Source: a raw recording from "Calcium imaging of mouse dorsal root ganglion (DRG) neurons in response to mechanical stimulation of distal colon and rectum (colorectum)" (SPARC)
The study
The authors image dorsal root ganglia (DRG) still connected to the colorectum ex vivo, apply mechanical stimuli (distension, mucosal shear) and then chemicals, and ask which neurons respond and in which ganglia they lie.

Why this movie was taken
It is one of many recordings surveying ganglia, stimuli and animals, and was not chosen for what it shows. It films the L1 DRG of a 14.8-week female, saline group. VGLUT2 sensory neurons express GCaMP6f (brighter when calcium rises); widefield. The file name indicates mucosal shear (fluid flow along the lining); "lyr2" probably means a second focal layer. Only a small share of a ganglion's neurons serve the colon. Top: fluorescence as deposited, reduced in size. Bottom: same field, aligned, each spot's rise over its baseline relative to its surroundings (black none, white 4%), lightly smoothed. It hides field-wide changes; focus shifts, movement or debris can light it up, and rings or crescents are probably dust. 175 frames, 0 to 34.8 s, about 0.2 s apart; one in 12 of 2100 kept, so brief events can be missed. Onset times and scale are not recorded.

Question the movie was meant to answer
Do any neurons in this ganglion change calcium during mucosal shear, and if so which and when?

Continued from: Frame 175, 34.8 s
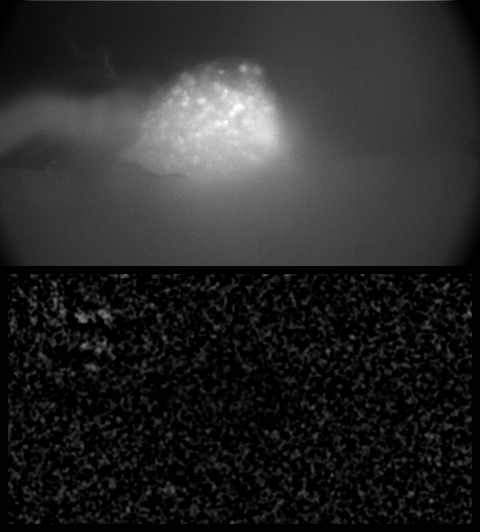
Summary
Colon afferents in the L1 DRG would turn shear at their endings into spikes. When spikes invade the soma, voltage-gated channels admit calcium and GCaMP6f brightens. Here one soma-sized spot in the middle of the mound rose within one frame at 10.6 s, stayed bright to 11.0 s and faded by about 12 s. It gained about 1.3% over a cell-sized disc (about 4% at its centre), clearly above the noise, and fits one spike or a very short burst. No other soma rose convincingly from 0 to 34.8 s.

The largest changes were mechanical. A loose fibre beside the nerve rocked from 4.8 to 5.8 s, more weakly from 27.0 to 28.0 s, and was thrown out from 30.4 s, then settled unevenly. At 30.4 s the whole mound brightened about 1.1% for one frame and then undershot, a tissue jolt rather than firing. The nerve's upper edge looked brighter from 30.8 to 34.2 s only relative to the band the fibre had vacated; its own fluorescence did not rise and its outline did not shift.

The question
One neuron probably changed calcium, briefly, at 10.6 to 12 s; I cannot say that shear drove it. The movie answers only partly, because stimulus onset is unrecorded. A guess is possible: in two other shear recordings of this ganglion the fibre also jerks at 3 to 5 s and again near 25 to 27 s, and under distension it jerks with the brightness steps that probably mark pressure changes. If the jerk at 4.8 s marks flow onset, the transient came about 6 s into flow. Two other shear recordings of this ganglion, labelled as other layers, showed no comparable transient. Soma-sized transients added to this movie were mostly detected at 3% but mostly missed at 2%, so strong bursts in visible cells are unlikely, while weak or very brief ones, blurred cells and other layers could be missed. A sparse response would fit L1: mucosal afferents are only about 4% of mechanosensitive fibres in the mouse splanchnic nerves, against 25% in the pelvic nerve (PMC6288476).

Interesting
1. The transient at 10.6 s has the speed expected of one or a few spikes; in a similar preparation single action potentials usually give more than 3% (PMC6513768). It could be shear-evoked, spontaneous or, less likely, a passing fluorescent fleck, since its outline stretches into a streak at 11.0 s. I am moderately sure it is calcium and unsure of its cause. The unthinned frames would show its rise, and repeated shear with a logged onset would show whether it recurs.

2. The ganglion shows almost no spontaneous activity in 35 s. Colon mucosal afferents are generally silent at rest (PMC6288476), and most other cells here do not serve the colon. I am fairly sure that strong bursts are absent, but not that cells are healthy. Electrical nerve stimulation or high potassium at the end would test viability and sensitivity.

3. The fibre's jerks and the ganglion's jolt at 30.4 s may report the stimulus itself, through a tug on the attached tissue, or only a bath disturbance. My confidence is low to moderate. Recording pump commands or colon pressure alongside the movie would decide it, and could supply the missing onset times.

